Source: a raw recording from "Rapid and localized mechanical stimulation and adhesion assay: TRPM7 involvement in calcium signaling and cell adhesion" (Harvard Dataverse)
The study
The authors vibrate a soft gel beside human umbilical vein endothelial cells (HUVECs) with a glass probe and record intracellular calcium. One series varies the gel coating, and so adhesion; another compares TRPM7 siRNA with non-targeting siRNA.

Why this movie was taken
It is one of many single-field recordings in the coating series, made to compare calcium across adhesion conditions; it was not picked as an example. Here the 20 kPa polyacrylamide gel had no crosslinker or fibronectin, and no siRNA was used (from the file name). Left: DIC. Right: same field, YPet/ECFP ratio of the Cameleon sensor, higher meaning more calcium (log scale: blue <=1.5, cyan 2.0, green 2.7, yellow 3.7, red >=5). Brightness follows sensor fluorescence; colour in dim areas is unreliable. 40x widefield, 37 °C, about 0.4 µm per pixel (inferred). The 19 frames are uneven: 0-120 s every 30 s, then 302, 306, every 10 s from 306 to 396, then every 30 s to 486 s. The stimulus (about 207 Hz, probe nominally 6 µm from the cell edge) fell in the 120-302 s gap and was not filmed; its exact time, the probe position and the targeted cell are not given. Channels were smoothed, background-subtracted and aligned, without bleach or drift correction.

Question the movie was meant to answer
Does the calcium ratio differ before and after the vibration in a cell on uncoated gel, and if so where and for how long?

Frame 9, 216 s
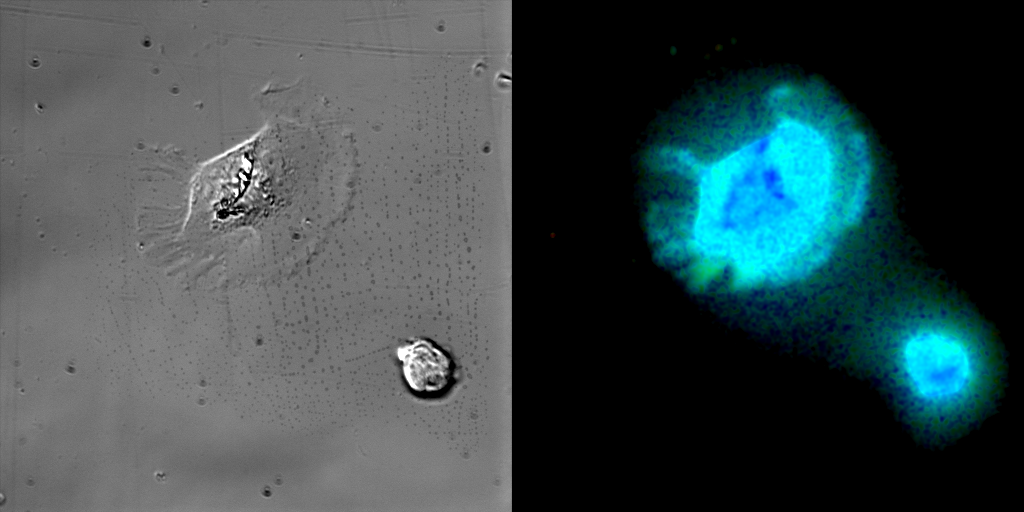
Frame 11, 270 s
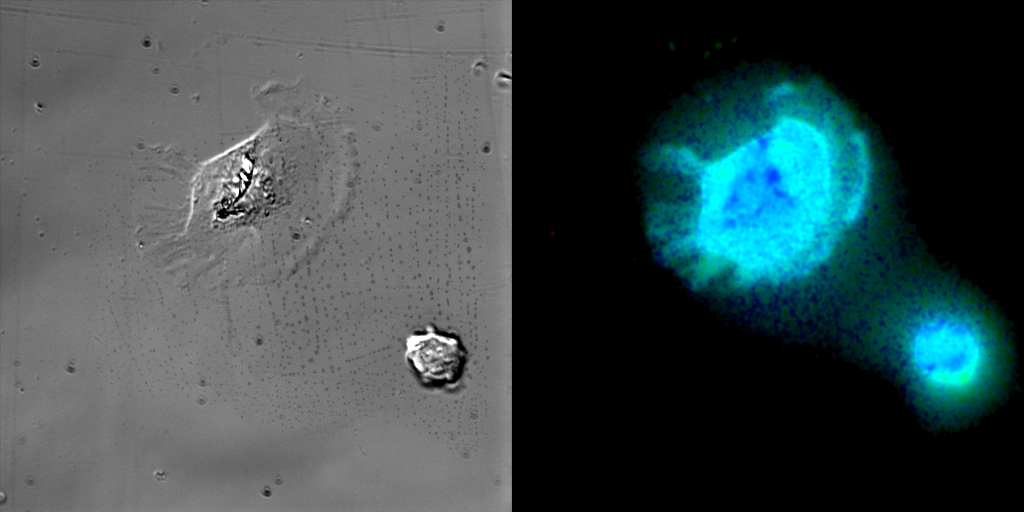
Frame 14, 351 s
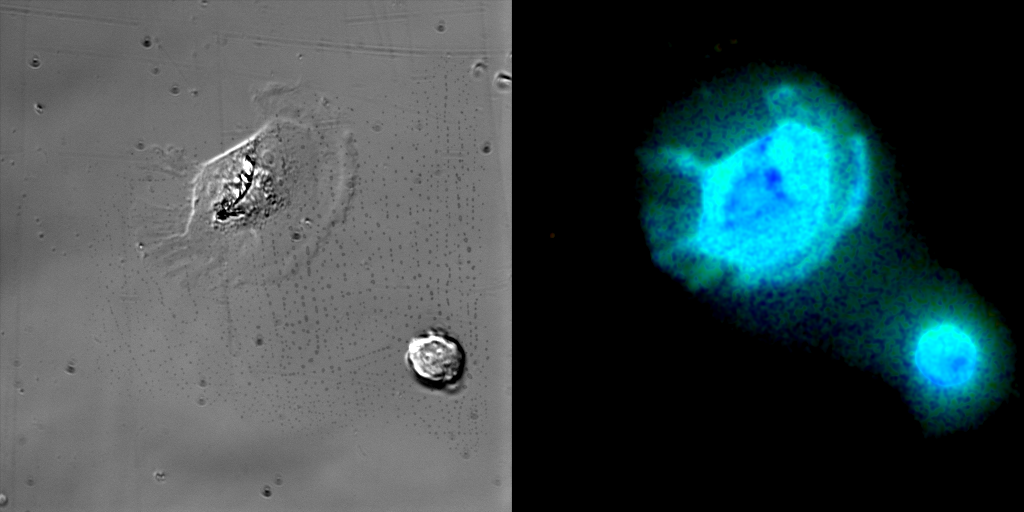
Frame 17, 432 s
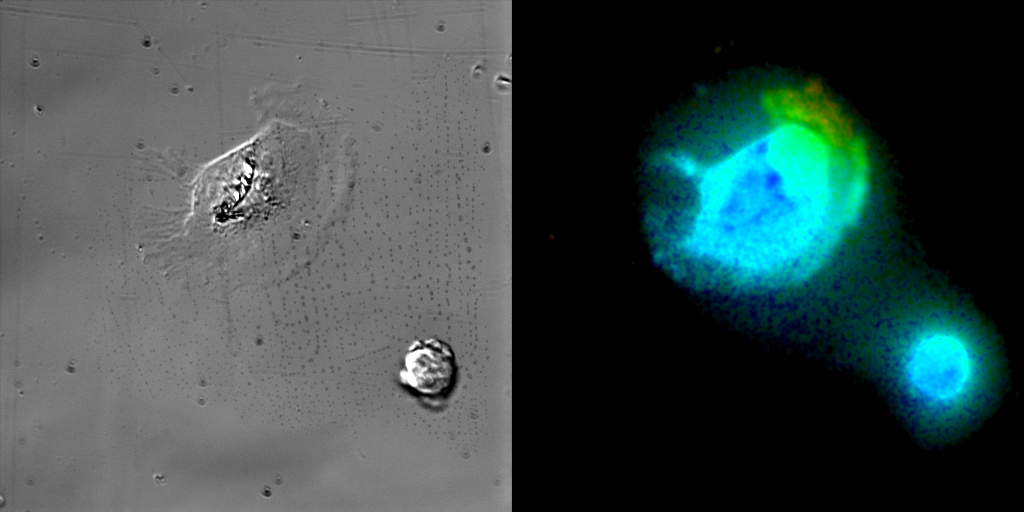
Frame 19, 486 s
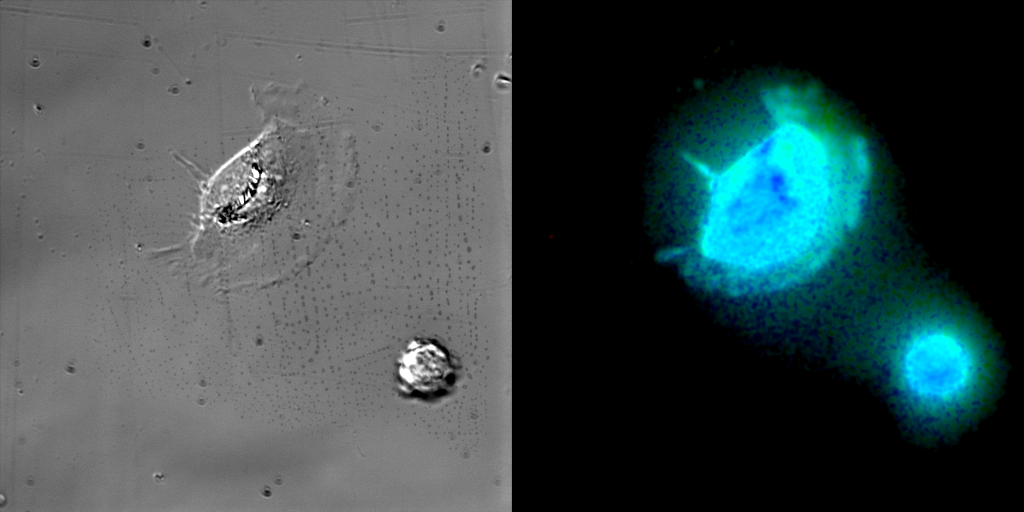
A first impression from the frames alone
A sensor-filled rim thickens before the second calcium rise and fades after it. The frames show the outer rim becoming brighter, broader and more continuous in frames 11-14 while its ratio is still near rest. Calcium then rises from frame 15 in the protrusion and along this rim, and by frame 19 the rim is dimmer. A distinct rim was also present during the first elevation in frames 1-2. A ruffle or thickened edge that forms some 30 s before calcium would place edge mechanics upstream of the calcium event (inference). Focus change or a slow calcium rise below detection could mimic this order.

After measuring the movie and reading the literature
Cell rim brightens before a nearby calcium rise
In one endothelial cell a strip of the edge brightened, perhaps by thickening, for about 40 seconds before calcium rose nearby, but calcium was strongest beside the strip rather than in it, and other edge brightenings were not followed by calcium, so no cause is shown.

The limits first. The order reported here rests on one calcium event in one cell; the only other testable edge event, in a second movie, lacks it. The tests that would show cause, or show that brightness means thickness, cannot be run on these data.

What is seen. Over 336-376 s a strip of the convex edge brightened. Rim minus inner strip rose from 2 (SD 3) to 37 in the middle arc and from 2 (SD 2) to 25-29 in the north arc, and a band following the edge agrees. The pooled rim ratio stayed at 1.95 and 1.94. Calcium rose at 386 s. The lead is 40-50 s by the first departure from noise, 20-40 s by a stricter rule. Drift, global focus change, edge advance and saturation do not explain it. A box outside the rim brightened slightly too, so glare or local blur may contribute.

What speaks against a causal reading. Calcium was strongest in the neighbouring protrusion (2.71 at 386 s, against 2.18, 2.01 and 1.98 along the rim). I then counted every edge brightening with flat ratio. In this cell, two of five were followed by calcium within a minute and three were not. Of the three sectors where calcium first crossed threshold, one had brightened. In two other movies, single brightenings had no calcium after them; in a third, an edge calcium rise had no brightening before it, though its frames were 30 s apart. Early on, the middle rim was still bright in frames 3-4 with calcium back at rest.

After the calcium rise the protrusion edge went from 114.5 to 107.5 px and the middle ridge vanished; the north ridge dimmed and partly returned. But the north edge had begun to ease back just before calcium was seen. This is mostly compatible with the protrusion, calcium pulse and retraction cycle reviewed in PMC4421034, which already proposes that front tension opens stretch-activated channels. What is left as new is the timing of one brightening against one pulse. The source paper's text does not treat edge shape and says no flickers were noticed.

The movie is smoothed, background-subtracted and shown as 8-bit colour, with the two channels not separable. That should not brighten one arc alone for 40 s, but widefield brightness cannot separate height from sensor redistribution or local focus.

Verdict: the observation is confirmed for this event; edge mechanics as the cause is untested, and the counts lean against it. Faster imaging with a height or membrane marker over many pulses would decide.

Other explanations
Percentages concern how the brightening and the calcium are related, separate from the cycle description.
1. Coincidence, or a shared upstream cause acting on both: about 65%. For: three of five edge brightenings had no calcium; one of three first-rising sectors had brightened. Against: closeness in place and time. Not separable here.
2. Rim or protrusion thickening or tension helps trigger the calcium: about 10% (rim itself about 7%). For: order, closeness, mild brightening of the protrusion (113 to 129). Against: the counts above and the calcium maximum lying outside the rim.
3. Calcium rose first but was missed: about 15%. Mean ratios changed by no more than 0.02 before frame 15, but brief flickers between 10 s frames, or small rises inside the averaged areas, cannot be excluded.
4. Local focus, tilt, glare or display processing: about 10%. For: the box outside the rim brightened too. Against: steady sharpness, and the S edge dimmed at the same time.
A delayed effect of the probe cannot be decided: the stimulus was not filmed, but a calcium elevation at the same protrusion was already present before it (frames 1-2).

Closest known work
Nearest: PMC4421034 (opened), a review of local Ca2+ pulses at the lamellipodium-lamella junction in protrusion, slight retraction and adhesion cycles, which also proposes that membrane tension in the protruding front opens stretch-activated TRP channels. Same: local edge pulse, protrusion and retraction, and the causal idea. Left as new: only the timing of one edge brightening against one pulse.
PMC8158756 (opened): review, TRPM7 and actomyosin at the front; no thickness timing in the passages read. It cites Tsai and Meyer 2012, not opened.
PMC3648797 (opened): front of the cell body of oligodendrocyte progenitors swells about 15% before accelerated migration; proposes swelling-activated Ca2+ channels. Differs: cell body, other cell type, slower.
PMC6685976 (opened): peripheral Piezo1 flickers evoked by MLCK-dependent traction; no rim thickening in the passages read.
PMC5428229 (abstract only): STIM1/ORAI1 Ca2+ entry supports ruffling, the opposite direction.

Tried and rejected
Drift, global focus change, fixed-box artefact of edge advance and a mean ratio pre-rise above 0.02 were tested and rejected; the same ratio measure detects the rises at frames 1-2 and 15.
Tested and came out against the causal claim: does edge brightening predict calcium? Two of five episodes here. Elsewhere in cells bright enough to use, NOTREAT-D1-C7 (04-23) and FN-D1-C8 each gave one brightening without a following calcium rise, and NORMAL-D1-C4 gave a calcium event without brightening. The dim NOTREAT-D1-C1 cells (04-27 and 04-20) were not counted: in the 04-27 cell the detector fired in most sectors, which I read as noise. The detector also fired on small or spreading calcium changes (for example NORMAL-D1-C4 at -60 deg, frame 5), which are not counted as events. Brightenings at -180 to -150 deg in frame 19 and at 60 deg in frame 5 have no usable follow-up.
Could processing have made it? The movie is 8-bit, smoothed over 1.5 px, background-subtracted per frame, and the make-up of the brightness is not stated; ECFP and YPet cannot be seen apart. Per-frame subtraction could shift all brightness but not one arc alone. Sector averaging can hide small calcium spots. Widefield projection cannot tell height from sensor redistribution or local focus.

